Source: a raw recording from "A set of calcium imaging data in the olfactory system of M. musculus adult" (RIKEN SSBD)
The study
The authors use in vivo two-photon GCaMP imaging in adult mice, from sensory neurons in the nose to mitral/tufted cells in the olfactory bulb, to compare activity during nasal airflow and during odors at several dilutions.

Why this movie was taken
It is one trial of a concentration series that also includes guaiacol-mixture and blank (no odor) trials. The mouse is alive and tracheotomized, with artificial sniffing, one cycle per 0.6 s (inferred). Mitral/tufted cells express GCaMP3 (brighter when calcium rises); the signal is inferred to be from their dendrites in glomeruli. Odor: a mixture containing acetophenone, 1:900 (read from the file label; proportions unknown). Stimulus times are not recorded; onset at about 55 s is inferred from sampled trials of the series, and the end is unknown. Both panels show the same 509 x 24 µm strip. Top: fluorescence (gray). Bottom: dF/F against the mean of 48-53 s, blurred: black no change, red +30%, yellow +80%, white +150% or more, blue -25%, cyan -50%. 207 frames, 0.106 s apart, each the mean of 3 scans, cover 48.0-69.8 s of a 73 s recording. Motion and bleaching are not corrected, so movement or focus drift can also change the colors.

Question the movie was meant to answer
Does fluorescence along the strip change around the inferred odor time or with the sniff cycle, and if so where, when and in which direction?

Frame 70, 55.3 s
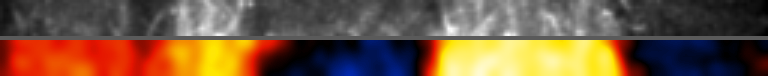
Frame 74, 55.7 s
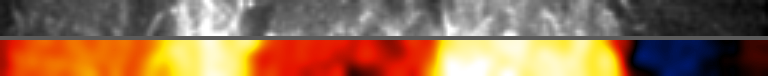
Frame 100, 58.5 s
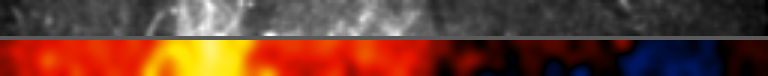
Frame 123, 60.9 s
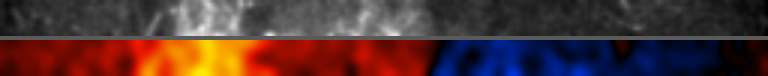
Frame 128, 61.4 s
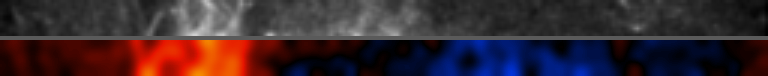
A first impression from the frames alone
Odor advances the sniff phase of the intervening dendrites by about a third of a cycle. Frames and earlier measurements: these dendrites miss the airflow upswing due near 55.4 s, rise from 55.6 s, then pulse every 0.6 s about 0.2 s earlier than their pre-odor phase predicts. Tissue beyond the first glomerulus keeps nearly its old timing. The old phase is back by the late sniffs. The notes report the same shift in two guaiacol trials and not in the blank. Inference: odor and airflow may reach these tufts by inputs with different delays, or a different mix of mitral and tufted cells dominates. The 0.1 s sampling and slow GCaMP3 limit precision.

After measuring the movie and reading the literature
Odor shifts one bulb region's sniff rhythm
In one small region of one mouse's olfactory bulb, the weak calcium pulse that follows each artificial sniff of plain air was replaced, in all four odor trials but not in the no-odor trial, by a stronger pulse at a clearly different moment of the sniff, an effect of a kind already described.

Two limits first. No pump signal came with the files, so timing rests on a clock fitted to pre-odor pulses. And the old rhythm did not come back in every odor trial.

Before odor, most of the strip pulses with each artificial sniff, presumably because moving air drives sensory neurons mechanically. The middle region peaks about 0.2 s apart from the right-hand tissue. During odor its pulse moves. In 28 of 28 odor cycles over four odor trials it is displaced by more than 150 ms, against 0 of 55 pre-odor cycles and 0 of 7 in the blank's odor window. Here the shift is -230 ms, 0.38 of a cycle, with an uncertainty near 30 ms from the fitted period. Rise, peak and trough move together and amplitude doubles. The guaiacol trials give -269, -270 and -326 ms. Late in the recording the old phase is back in three odor trials, but 7 of 7 late cycles remain shifted after the strongest guaiacol mixture.

Processing did not make this. Synthetic data averaged over three scans return the true shift within 4 ms, and gamma or indicator decay changes nothing. An illustrative model of larger pulses through GCaMP shifts phase by at most 20 ms. Movement is about 0.66 µm and six sub-regions agree.

The reading needs narrowing. The 'intervening dendrites' are a sharply bounded block about 107 µm wide, probably a glomerulus. It is not always alone: in this trial its left neighbor g1 shifts by -194 ms in 7 of 7 cycles, though only about -110 ms in guaiacol trials. The first responder moves little or pulses too weakly to judge. The right-hand tissue slips 46-66 ms later in odor trials. 'Advance' is a convention: three odor trials skip a beat at onset, one creeps earlier. The far left region also responds in the blank, so the blank may not be stimulus-free.

The cause is untested. A second, larger odor drive nearly opposite in phase to the airflow drive would suffice in 4 of 4 odor trials, but inhibition could retime the pulse equally well. Mitral and tufted cells are not separated.

Little is new. The nearest paper I opened, PMC7378796, shows putative mitral cells firing about 62 ms earlier under odor. The probable source, Iwata and colleagues 2017, could not be opened; its title names phase coding of odor identity, and PMC12506969 cites it for that. What remains is one trial with a lasting shift, most simply residual odor. All data come from one strip in one mouse.

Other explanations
1. GCaMP3 kinetics or larger pulses: an illustrative model with assumed parameters shifts phase by at most 20 ms, and linear deconvolution with decay 0.15-0.6 s leaves -228 ms in Acp and the blank at -3. Under 3%.
2. Frame averaging, gamma or ROI averaging: a synthetic 3-scan-averaged series with true shifts of 0, -100, -230 ms returns 0±4, -100±3, -230±1; leaving gamma in changes nothing. Spatial mixing of units is limited by six agreeing sub-ROIs. Under 2%.
3. Wrong or changed pump clock: against it, the right tissue moves only +46 to +66 ms, opposite in sign, and the blank is flat. A pump change of some tens of ms in odor trials is not excluded, because no pump trace exists. Under 3% for the whole effect.
4. Motion or focus: about 0.66 µm, correlation with the reference 0.96. Slow focus change is possible later in the record (correlation 0.91-0.95), but does not explain a cycle-locked shift. Under 2%.
5. Bleed-through from bright neighbors: against it, sharp borders, and in Gua trials g1 has a different phase and half the amplitude. In Acp g1 and the middle share similar phase and amplitude, so that trial alone could not exclude it. Under 3%.
6. Mitral advance over tufted: putative mitral cells fire about 62 ms earlier under odor (PMC7378796); about four times too small alone. Cannot be tested here.
7. Delay rather than advance: three odor trials skip a beat at onset, Gua100 instead has two short intervals. Undetermined.

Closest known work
Nearest paper opened: PMC7378796. Whole-cell recordings: putative mitral cells advance spikes under excitatory odor (268.6 to 206.7 ms after inhalation), putative tufted cells do not. Same kind of effect; differs in single cells, ordinary breathing and a shift of about 62 ms, against 230-275 ms in a glomerulus-sized region here.
Nearest overall, no PMC copy found and not opened: Iwata et al. 2017, probably these very data.
Also opened: PMC6597857 (artificial inhalation, clean-air responses too rare to compare latencies); PMC12506969 (only cites the phase code); PMC13116878 (cites Iwata for airflow-driven glomeruli); PMC6306510 (cites Iwata for peripheral sniff modulation). PMC3027679, abstract opening only: nasal flow rate and bulbar odor response in rats.
Left as new: nothing established; only the size in this region and one trial with a lasting shift.

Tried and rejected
- 'Old phase always returns': true in 3 of 4 odor trials, not Gua 1:100.
- 'Only the middle shifts': rejected for Acp, where g1 shifts in 7/7 cycles; in guaiacol trials g1 shifts by under half as much.
- 'All responders shift by a large amount': rejected; g2 moves only -46 and -52 ms in two guaiacol trials and is too weakly pulsing in Acp and Gua100.
- 'Intervening dendrites': replaced by a probable glomerulus (inferred).
- Assumed 0.6 s period gave slow apparent drift; refitted at 0.598 s.
- Earlier quoted ±3 ms errors omit period uncertainty; about ±30 ms added.
- Registration first failed on an argument; redone by correlation.
- Left region: too weak before odor (1-4%), and it also responds in the blank from about 55.7 s, so the blank is not wholly free of a stimulus response; not used.
- PMC3636718 and PMC6596515 unavailable; PMC12236928, PMC5684307, PMC9008203 and PMC8369031 gave nothing on this shift.

